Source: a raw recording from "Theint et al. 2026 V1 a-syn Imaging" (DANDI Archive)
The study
Lewy body dementias involve alpha-synuclein aggregates in cortical neurons and impaired visual perception. Thy1-jRGECO1a mice were injected in primary visual cortex (V1) with alpha-synuclein pre-formed fibrils, which seed aggregates, or a control solution, then imaged awake through a cranial window over the following months.

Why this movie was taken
It is one of many recordings of spontaneous or visually evoked activity, not chosen for its content. Awake head-fixed mouse 122, 8 months after injection (fibrils or control not stated), V1, 50 µm deep, two-photon. jRGECO1a, a red calcium indicator, brightens in neurons and their processes when they fire; aggregates are not reported. Left: fluorescence, fixed contrast. Right: dF/F above each pixel's 30th percentile in this clip, black 0% to white +60%; faint flickering grain is photon noise. Gratings in one of 8 directions were shown to the opposite eye for 1 s, with 3 s of gray between; onset times and directions are not in the file. Clip 0 to 59.6 s, 150 frames, each averaging 4 raw frames (10 Hz), so 0.4 s apart; an excerpt of a longer recording. Pixels 1.1 µm. Rigidly aligned and smoothed; depth motion and bleaching remain uncorrected.

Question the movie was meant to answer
What activity, if any, appears in this superficial V1 field while gratings are shown, and where and when?

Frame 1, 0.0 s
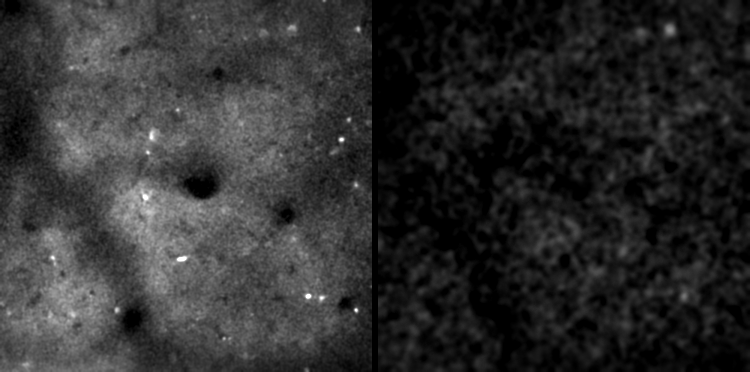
The field lies 50 µm down, in layer 1 of V1, where pyramidal neurons in deeper layers send their apical tuft dendrites to meet long-range and local axons. These processes, too fine to resolve here, blend into a textured jRGECO1a glow, the neuropil, with no clear ring of cell bodies. Round dark gaps are probably vessels diving into cortex, and the broad dark bands probably shadows of pial vessels above. The compact bright puncta could be dendrites or boutons seen end-on, or indicator or pigment stored in lysosomes, which is known for red indicators of this type; only calcium transients would mark them as active.

When a grating drives V1, spikes and synaptic input open calcium channels, and calcium binding brightens the indicator. The recording asks whether this aged circuit, with or without seeded alpha-synuclein, produces such responses, and whether they are local or field-wide.

At the start the network is quiet. Most neuropil sits close to baseline, with only a weak, diffuse rise beside and below the central vessel, barely above noise. Two small puncta at the upper edge are modestly elevated, coinciding with structures in the fluorescence, so a few processes may be active. One frame cannot tie this to a grating.

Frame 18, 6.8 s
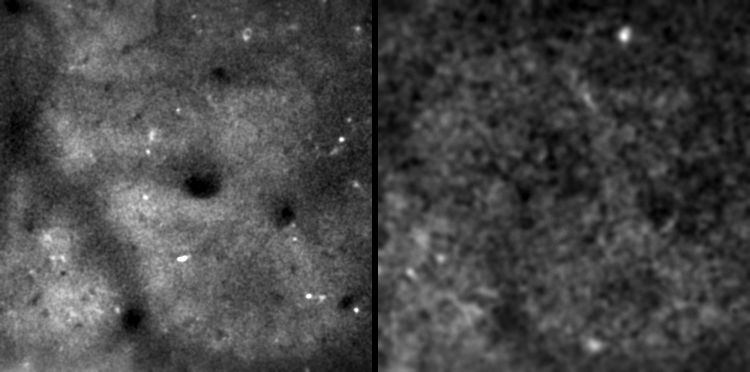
Layer 1 moves from local activity and weak, brief rises to a broad neuropil rise of about 14% by 6.8 s, strongest in the dendrite-rich patch beyond the oblique vessel shadow. Smaller broad rises (5 to 8%) at 0.4 to 0.8, 2.4 and 5.6 to 6.4 s come first, and at 3.6 s nearly the whole field drops below baseline. Many tufts and axons are probably receiving shared input at 6.8 s; the rise comes about 4 s after the one at 2.4 s, as a grating could produce, though arousal could also drive it. The short streak above the central vessel is probably a dendrite segment.

Individual elements fire on their own schedule. One near the upper edge is bright from 0.8 to 2.8 s, dims by 3.2 s and flashes again at 6.8 s. It forms a ring about 10 µm wide, so it may be a small superficial cell body with a dark nucleus. At 3.2 s its outline and a faint neighbouring ring are still in view, so calcium clearance explains the dimming better than depth motion. As it fades, a second ring with a tapering process lights up near the right-hand puncta at 2.8 to 3.2 s, and an element to the right of the first ring is active at 5.2 to 6.4 s. The brightest puncta stay mostly flat in dF/F, favouring stored indicator or pigment.

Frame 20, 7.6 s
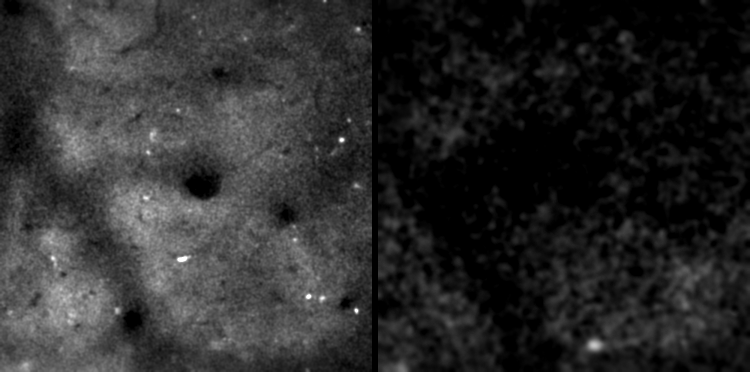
The broad neuropil rise collapses within 0.8 s, returning much of layer 1 to near baseline. By 7.2 s the decline is deepest around the central vessel; by 7.6 s it covers most of the field, leaving weak elevation mainly in the lower part, including tissue near the lower-right vessel. Shared input to these tufts and axons has probably ended, with calcium being pumped out and buffered; in cell bodies of Thy1-jRGECO1a lines the signal halves in about 0.11 to 0.18 s [PMC6181368], so such a fall is within the indicator's reach. The dendrite-like streak and the paired puncta beyond the oblique vessel shadow are gone by 7.2 s, while the putative cell near the upper edge fades to a trace.

One spot near the lower edge instead stays high at 7.2 and 7.6 s, suggesting a process or small cell with its own calcium signal.

The decline may not be purely neuronal: thin dark, capillary-like lines sharpen, and both the bright ring and its fainter neighbours drop out of the fluorescence, so a shift in depth probably contributes to what is lost here.

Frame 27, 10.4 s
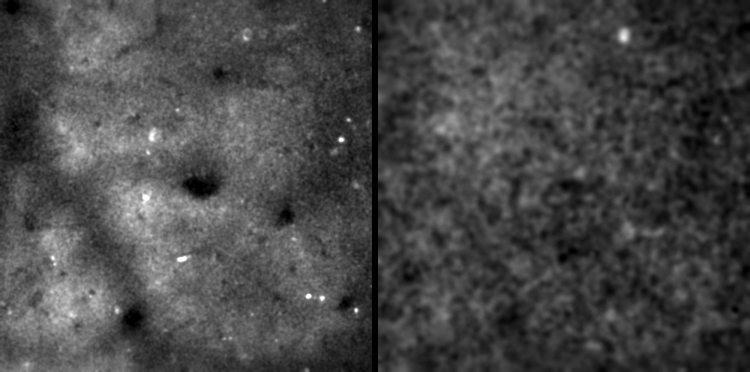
Layer 1 goes through a deeper lull and then becomes broadly active again. After a brief partial recovery at 8.0 s, the neuropil is quietest at 8.4 to 8.8 s, when only tissue near the lower-right vessel still glows; it then brightens across nearly the whole field by 9.6 s and reaches about 14% at 10.4 s, most strongly in the upper-left tissue. Tufts and axons are probably receiving renewed shared input. Broad rises have now peaked at 2.4, 6.8 and 10.4 s, close to the 4 s grating cycle, so visual drive is plausible, though three rises cannot establish locking and arousal could also drive them.

Local elements follow their own timing. The lower-edge spot weakens at 8.8 s and fades by 10.0 s, while a separate spot just above it is bright at 9.6 and 10.0 s, then fades. Such brief, staggered signals suggest individual processes or small cells.

The putative cell near the upper edge brightens gradually from 9.2 s and its ring is bright again at 10.4 s, with the faint neighbouring ring also in view at 10.0 s. The cell gains far more than its neighbour, so it is probably firing again, although the tissue was still drifting in depth here and some of the change may be refocusing.

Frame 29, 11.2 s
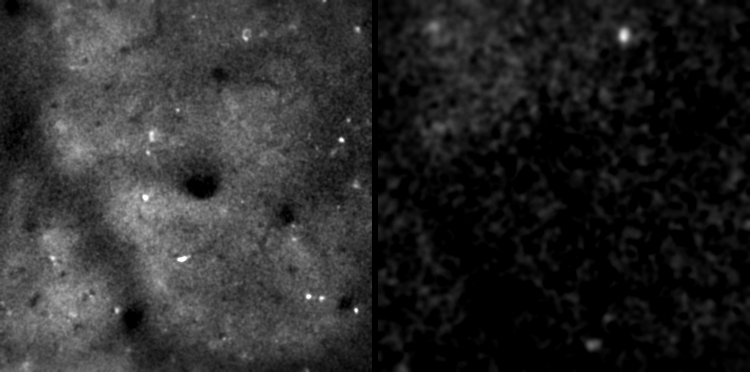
Layer 1 drops out of its second strong active period, and this time local elements clearly outlast it. The neuropil dims modestly by 10.8 s, then falls to near baseline across most of the field by 11.2 s, leaving a weak rise only in the upper-left tissue where activity had been strongest. Shared input to the tufts and axons has probably ended. Most of the loss falls within one 0.4 s step, which calcium clearance could produce in this fast indicator, but capillary-like lines sharpen at the same moment, so a depth shift may add to it. This collapse comes about 3.6 s after the last, still too few repeats to establish grating locking.

The putative cell near the upper edge stays bright and keeps its ring at 11.2 s even as the lines sharpen and the neuropil falls, as expected if the cell has its own calcium signal. A spot near the lower edge, the one seen at 7.6 s, also reappears by 10.8 s and persists, again as the surrounding neuropil falls.

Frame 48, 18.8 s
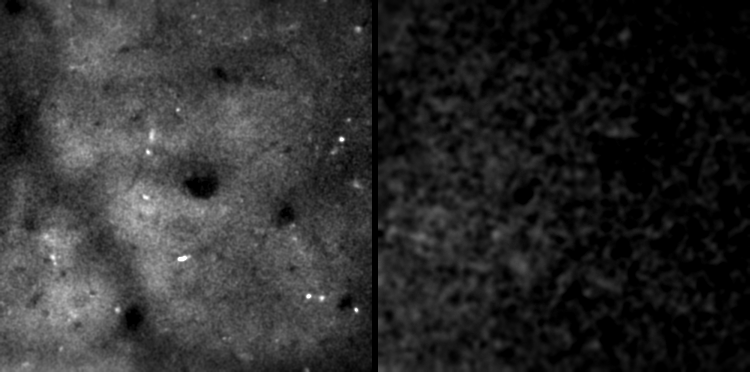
Layer 1 becomes active twice more, falls into its deepest lull so far, then recovers weakly. At 12.4 to 12.8 s the neuropil brightens in patches, strongest near the lower-right vessel and above and left of the central vessel; it drops below baseline at 13.6 s, rises again across most of the field at 14.0 to 14.8 s, and by 15.6 s has fallen about 15% below baseline everywhere. Isolated bright puncta hold their contrast through that dip, so dimmer excitation or blocked light does not explain it; many tufts and axons probably fell quiet together. The lower-right patch then rises almost alone at 16.4 s, before a diffuse rise at 18.4 s favours the left side and lingers at 18.8 s.

Two rhythms are emerging. Broad rises at 2.4, 6.8, 10.4, 14.4 and 18.4 s are about 4 s apart, like the gratings, and the lower-right patch, active near 0.8, 8.0, 12.8 and 16.4 s, keeps a similar spacing about 2 s out of step. Both suggest visual drive, with different tissue responding at different moments.

The putative cell near the upper edge outlasts the neuropil lull, bright through 14.0 s and nearly dark by 15.2 s, a calcium signal of about 4 s that probably reflects repeated firing.

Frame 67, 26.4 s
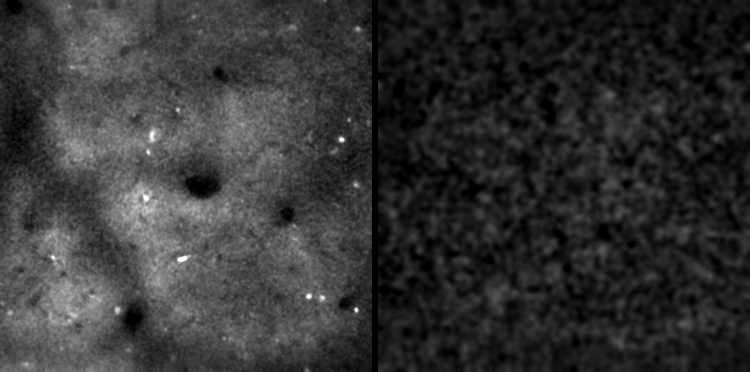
Layer 1 settles into weaker fluctuations, with none of the strong field-wide activation seen near 6.8 and 10.4 s. The neuropil rises modestly at 20.0 s, mainly in the upper field and around the central vessel, falls back by 21.2 s, then rises across most of the field by about 9% at 22.0 s. It sinks to baseline by 23.2 s and ends diffusely elevated at 26.4 s. Shared input to tufts and axons is probably weaker here, through lower arousal or less effective gratings, but the 22.0 and 26.4 s elevations still fall near the 4 s rhythm.

The lower-right patch is quiet at 20.0 s but glows at 20.8 s and again at 24.0 to 24.4 s, keeping its own 4 s spacing out of step with the surrounding tissue. A local group of processes responding at a different moment in each grating cycle could explain this.

The element to the right of the putative cell near the upper edge is faint at 21.2 and 22.4 s, brightest at 24.0 s and gone by 26.4 s, which suggests a local calcium signal; the ring itself stays dark.

A bright punctum left of the central vessel rises at 20.0 s while changing shape, so my "stay mostly flat" was too broad; the tissue shifts at about 19.6 s, so depth motion may explain it.

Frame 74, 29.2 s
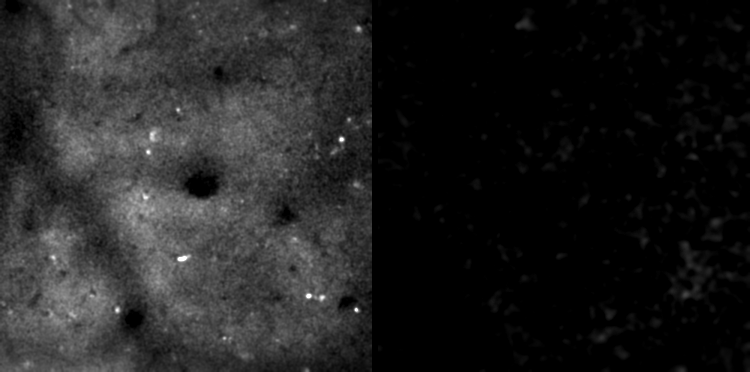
Layer 1 produces one broad activation, then falls back into a near-silent lull. The neuropil brightens at 26.8 s and peaks at 27.2 s, about 10% above baseline, mainly in the lower field on both sides of the oblique vessel shadow. Tufts and axons there probably receive a brief shared input, from a grating or a change in arousal; the peak comes slightly late for the 4 s rhythm of the earlier rises. Most of it is gone by 27.6 s, which this indicator's fast decay allows once that input ends. The remaining glow then fades unevenly, with the lower-left tissue already silent at 28.8 s.

By 29.2 s only a weak patch near the lower-right vessel and a faint small spot near the upper edge, well to the left of the putative cell, stand out. The patch is again active about 4 s after its last rise, as neighbouring groups of processes driven at different moments would be. Fine structure elsewhere changes little as the lull deepens, so waning input explains it better than a depth shift.

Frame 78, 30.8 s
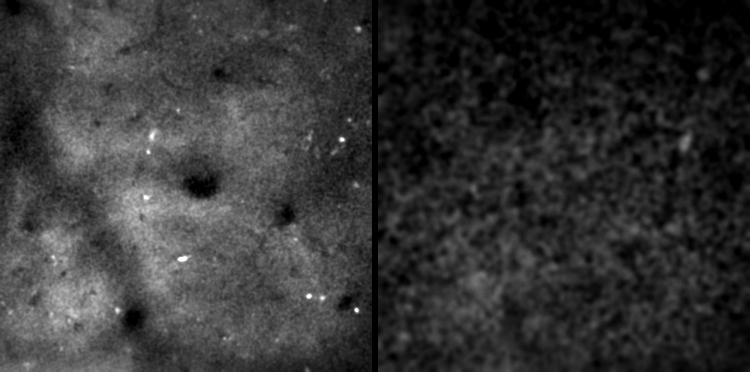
Layer 1 passes through near-complete silence and then reactivates broadly. The weak patch near the lower-right vessel fades through 29.6 s, and at 30.0 s almost the whole field drops about 12% below baseline. Isolated bright puncta keep their contrast while the diffuse glow falls, so a change in excitation or collected light does not explain it; tufts and axons across the field probably lost shared input. Neuropil then rises within 0.4 s, first mainly in the left and lower tissue, and by 30.8 s it spreads across most of the field. It is strongest in the lower-left part beside the oblique vessel shadow and weakest along the upper edge. Many tufts and axons probably receive a new common drive.

The rise peaks 3.6 s after the one at 27.2 s and fits the 4 s spacing of the earlier rises, so a grating is a plausible trigger, but arousal remains possible. The lower-right patch does not lead it.

A short streak near the right-hand puncta brightens at 30.8 s. It is the ring with a tapering process that lit up near 3 s, and the neighbouring puncta hold steady, so a small cell or process with a calcium signal is the likelier reading.

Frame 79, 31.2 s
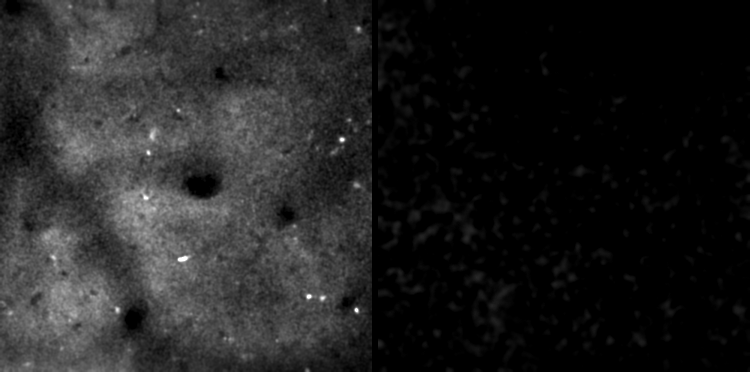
Layer 1 loses its broad activation almost as quickly as it gained it. The neuropil that was elevated across most of the field at 30.8 s is near or below baseline at 31.2 s, with only faint remnants toward the left edge and in the lower-left tissue, where the rise had been strongest. Shared input to the tufts and axons has probably stopped. In cell bodies of Thy1-jRGECO1a lines the signal halves in about 0.11 to 0.18 s [PMC6181368], so calcium clearance can account for such a loss in one 0.4 s step.

The capillary-like lines are no sharper at 31.2 than at 30.8 s, so a depth shift is not needed to explain the fall. The small ringed element near the right-hand puncta fades in the same step, leaving only its faint tapering process, as a brief calcium signal would. The rise and fall therefore look like one short, field-wide event in the neuropil, about as brief as a response to a 1 s grating could be, although a change in arousal could do the same.

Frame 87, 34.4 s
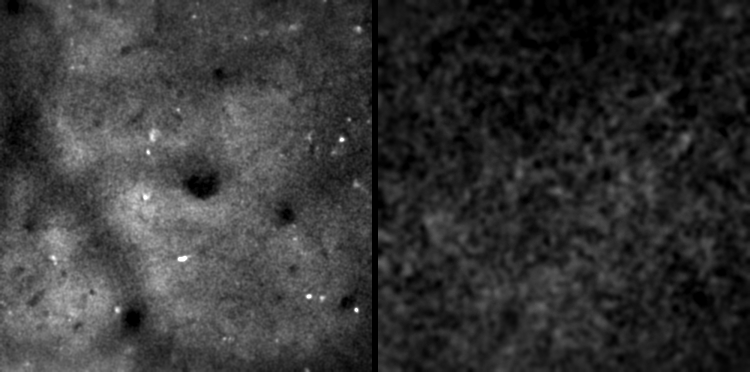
Layer 1 recovers gradually from the lull, with local signals preceding a more even rise. Faint neuropil activity appears on the right side at 31.6 s, strengthens by 32.0 s and peaks around the lower-right vessel at 32.8 s, then mostly fades by 33.2 s. Capillary-like lines stay fairly sharp during this patch, so calcium entry into a local group of tufts and axons explains it better than a depth shift.

The timing is telling: this patch also rose near 8.0, 12.8, 16.4, 20.8, 24.4 and 28.8 s, close to every 4 s, about 2 s after each broad rise. Visual drive that reaches this tissue later in the grating cycle could produce that, though without onset times its phase cannot be read.

Brief signals follow at the lower edge (33.2 s), in a spot above the lower-right vessel (33.2 to 34.0 s) and at the upper edge (34.0 s), the last from the element to the right of the putative cell; all have nearly gone by 34.4 s. The neuropil is then diffusely elevated by about 7%, mainly in central and lower tissue, roughly 4 s after the 30.8 s rise.

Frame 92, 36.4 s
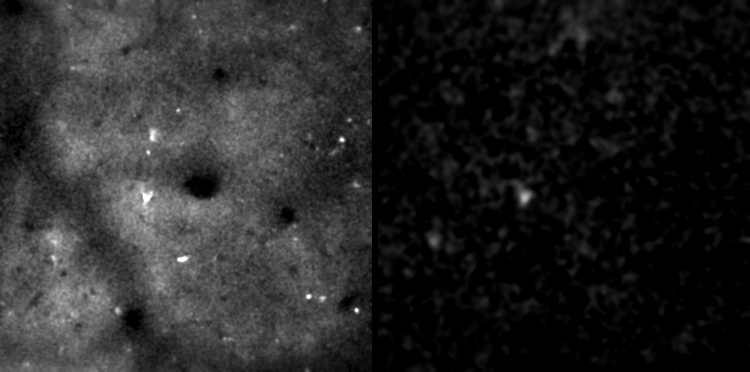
Layer 1 loses its diffuse activation and slides into another lull. The neuropil dims stepwise, lingering in the lower field at 34.8 s, and by 36.4 s most of it is at or below baseline. This slower fall fits waning input to tufts and axons, with calcium clearance following. The lower-right tissue is silent at 36.4 s, when its own 4 s rhythm would predict a rise, so that patch skips this cycle; a direction-tuned input could do so.

The small ringed element with a tapering process near the right-hand puncta brightens again at 34.8 s, 4 s after its last signal, which favours calcium over refocusing. A separate element near the upper edge, to the left of the putative cell, peaks at 36.0 s and fades.

The strongest signal begins left of the central vessel as a diagonal streak at 35.6 s, then becomes compact and persists through 36.4 s. The bright punctum there simultaneously becomes V-shaped. Calcium in a small cell or dendrite is possible, but the tissue drifts in depth from about 34.4 s and the punctum has changed outline before, so refocusing on a stored-indicator or pigment deposit remains a strong alternative.

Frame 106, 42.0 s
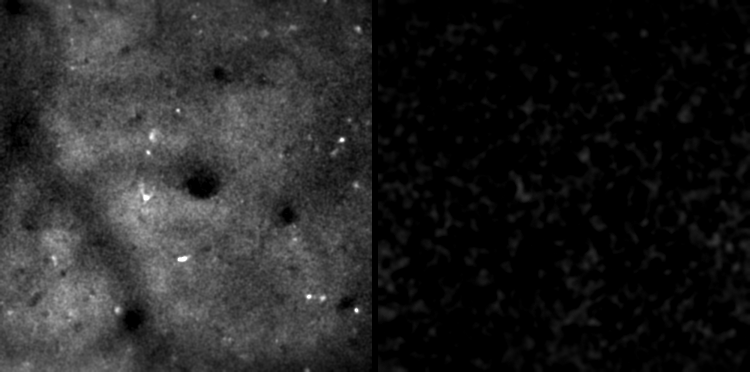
Layer 1 stays weakly active, then falls almost silent. A faint neuropil rise covers most of the field at 37.2 s and peaks modestly at 38.4 to 38.8 s, strongest in the left and lower tissue; it retreats from the lower-right tissue by 39.2 s and is patchy at 40.0 s, favouring the central and upper-right parts. It thins by 41.2 s and is nearly gone by 42.0 s. Input to tufts and axons is probably weak and uneven, then drops further. The 38.8 s peak keeps the 4 s spacing, and the ringed element near the right-hand puncta lights up with it, 4 s after its last signal. The lower-right tissue stays quiet near 40.4 s, so its own rhythm skips this cycle.

Near the upper edge, three separate elements are bright together at 40.0 s, none of them the putative cell. The one farthest right, also bright at 37.6 s, stays bright through 41.6 s and is gone by 42.0 s. Outlasting its neighbours suggests its own calcium signal.

The V-shaped structure left of the central vessel vanishes at 38.4 s, peaks at 40.0 to 40.4 s and fades. A punctum above it weakly follows at 37.2, 39.2 and 40.0 s, which suits a depth shift, though a shared calcium signal remains possible.

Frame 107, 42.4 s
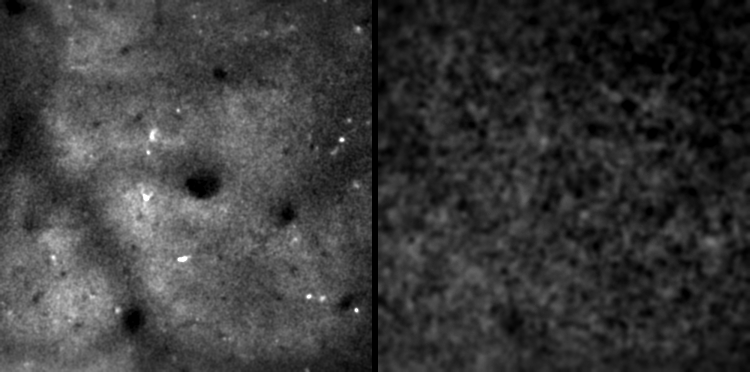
Layer 1 leaves its near-silent state within 0.4 s as a neuropil rise of about 9% spreads across most of the field. It is strongest in the left and lower tissue on both sides of the oblique vessel shadow, and weakest toward the upper right. No single process or putative cell stands out, and the upper-edge elements stay quiet, so the signal looks like many tufts and axons receiving shared input together.

This distribution resembles the rise that began near 30.4 s, three 4 s cycles earlier, and broad peaks also came at 34.4 and 38.8 s. The repeated spacing makes a grating contribution the likelier trigger, although arousal can still set how strong each rise is, and onset times are not recorded.

Capillary-like lines do not blur as the neuropil brightens, so the rise probably reports calcium entry rather than a change of depth.

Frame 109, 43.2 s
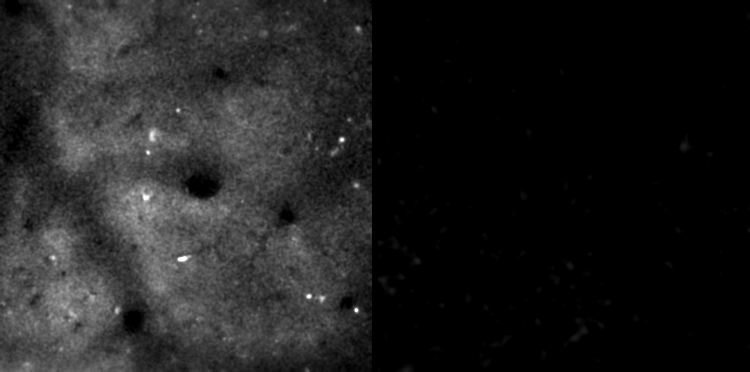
Layer 1 falls from broad activity to near-complete silence. At 42.8 s the neuropil still glows in the left and lower tissue but has thinned toward the upper right; by 43.2 s almost the whole field is at or below baseline, about 7% under it on average. Waning shared input followed by calcium clearance explains this, since a 0.4 s step spans more than two of the half-decay times reported for Thy1-jRGECO1a neurons [PMC6181368]. Capillary-like lines do not sharpen measurably, so a depth shift is not needed, although the V-shaped structure becomes compact.

This abrupt fall comes 12 s after the 31.2 s one, and those near 7.6 and 11.2 s fit a similar 4 s spacing, as brief responses to a repeating grating would.

The small ringed element near the right-hand puncta brightens at 42.8 s and faintly outlasts the neuropil. It has now lit up at 30.8, 34.8, 38.8 and 42.8 s, just after or with each broad rise, while the puncta beside it stay constant. A small cell or process answering the same drive fits this better than refocusing.

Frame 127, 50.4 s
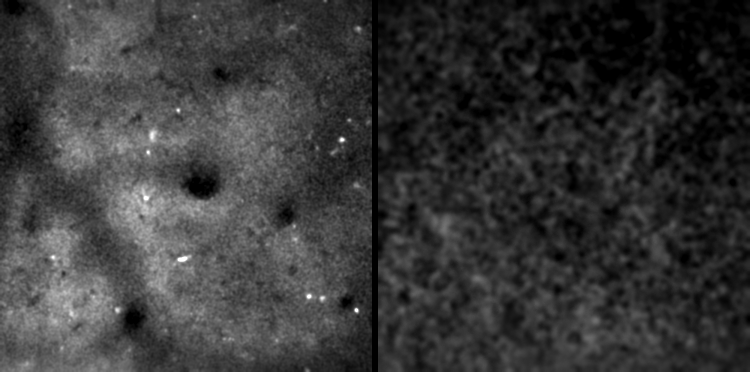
Layer 1 emerges from near-silence, becomes active across much of the field, falls into a deep lull, then reactivates more broadly. Neuropil is only sparsely elevated at 44.4 and 45.6 s, then brightens to a peak at 46.4 s, mainly in the left and lower tissue. By 48.0 s it lingers chiefly in the lower field, with the lower-right patch glowing at 48.4 to 48.8 s. At 49.6 s the whole field drops about 15% below baseline while isolated puncta keep their contrast, so tufts and axons probably fell quiet together rather than the light dimming. By 50.4 s the neuropil is elevated nearly everywhere except toward the upper right.

Peaks at 42.4, 46.4 and 50.4 s extend those near 30.8, 34.4 and 38.8 s. That makes repeated visual drive to tufts and axons the most plausible explanation, and capillary-like lines stay sharp at 50.4 s, giving no sign that movement produces the rhythm. The ringed element near the right-hand puncta joins again at 47.2 s.

Two elements near the upper edge stand out from 47.6 to 48.8 s, persist faintly at 49.2 s and do not join the 50.4 s rise, suggesting separate local calcium signals. The V-shaped structure also brightens at 47.6 to 48.8 s; its changing outline leaves refocusing and calcium both possible.

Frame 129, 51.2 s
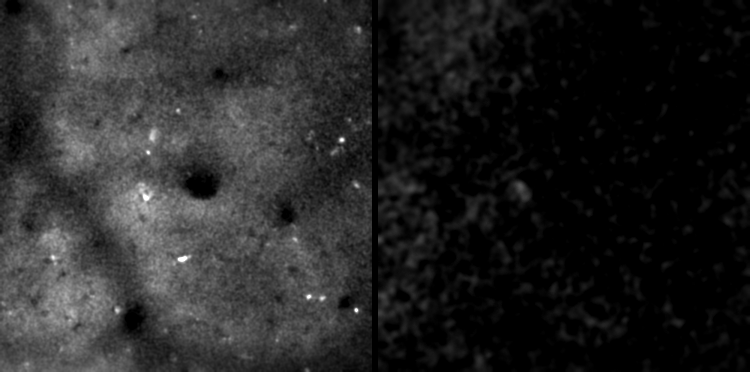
Layer 1 loses its broad activation in two steps, one small and one large. By 50.8 s the neuropil has thinned toward the upper right but still glows in the left and lower tissue. By 51.2 s most of the field is near baseline, with weak activity left only along the left side and upper left. Waning input to tufts and axons fits the first step, and clearance of calcium once it ends fits the second, since 0.4 s is more than two half-decay times for jRGECO1a in neurons of Thy1 lines [PMC6181368]. Small dark vessel profiles give no clear sign of a depth shift.

This collapse falls 8, 20 and 40 s after those at 43.2, 31.2 and 11.2 s, which strengthens the case for a 4 s rhythm and so for grating-driven neuropil, with arousal or movement perhaps setting its strength.

The structure left of the central vessel brightens as a streak, then becomes compact, repeating its 35.6 to 36.4 s sequence as its outline turns V-shaped again; refocusing or its own calcium signal could do this. The spot near the lower edge that was active early in the clip returns weakly at 50.8 s, and a short process beside the oblique vessel shadow brightens only then, both possibly local calcium signals.

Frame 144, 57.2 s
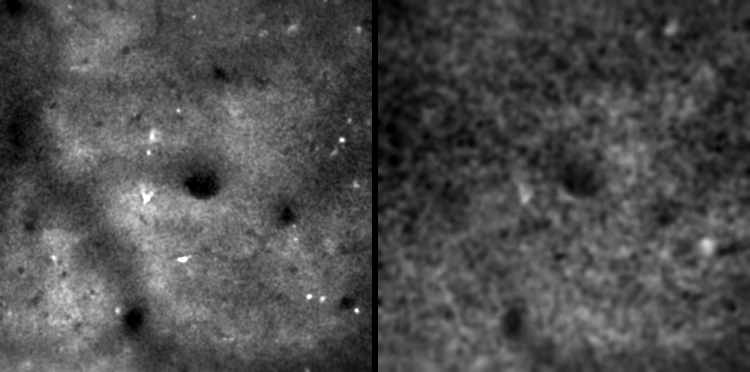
Layer 1 goes silent, activates twice, and ends in its strongest field-wide rise of the clip so far, about 17% above baseline. Weak activity lingers only on the right side at 52.0 s; by 52.4 s the whole field has dropped about 15% below baseline, and it climbs back slowly through 53.6 s. Isolated puncta keep their contrast throughout, so this looks like tufts and axons falling quiet together, not dimmer light. A modest rise at 54.4 s favours central and lower tissue and fades by 55.2 s.

By 57.2 s almost all the neuropil is bright, suggesting strong shared input. The puncta gain almost no contrast, arguing against brighter excitation; the dark vessels cannot be used for this because they sit at the bottom of the display range. Fine structure shifts slightly and the V-shaped structure returns, so some movement probably accompanies the rise, perhaps with arousal.

The 54.4 s rise follows the 50.4 s one by 4 s, but the next comes only 2.8 s later, so this strongest event falls off the rhythm and may be arousal rather than a grating. The element to the right of the putative cell leads it, from 55.6 s. A compact spot above the lower-right vessel, where one also appeared at 33.2 to 34.0 s, brightens at 57.2 s; both may carry local calcium signals.

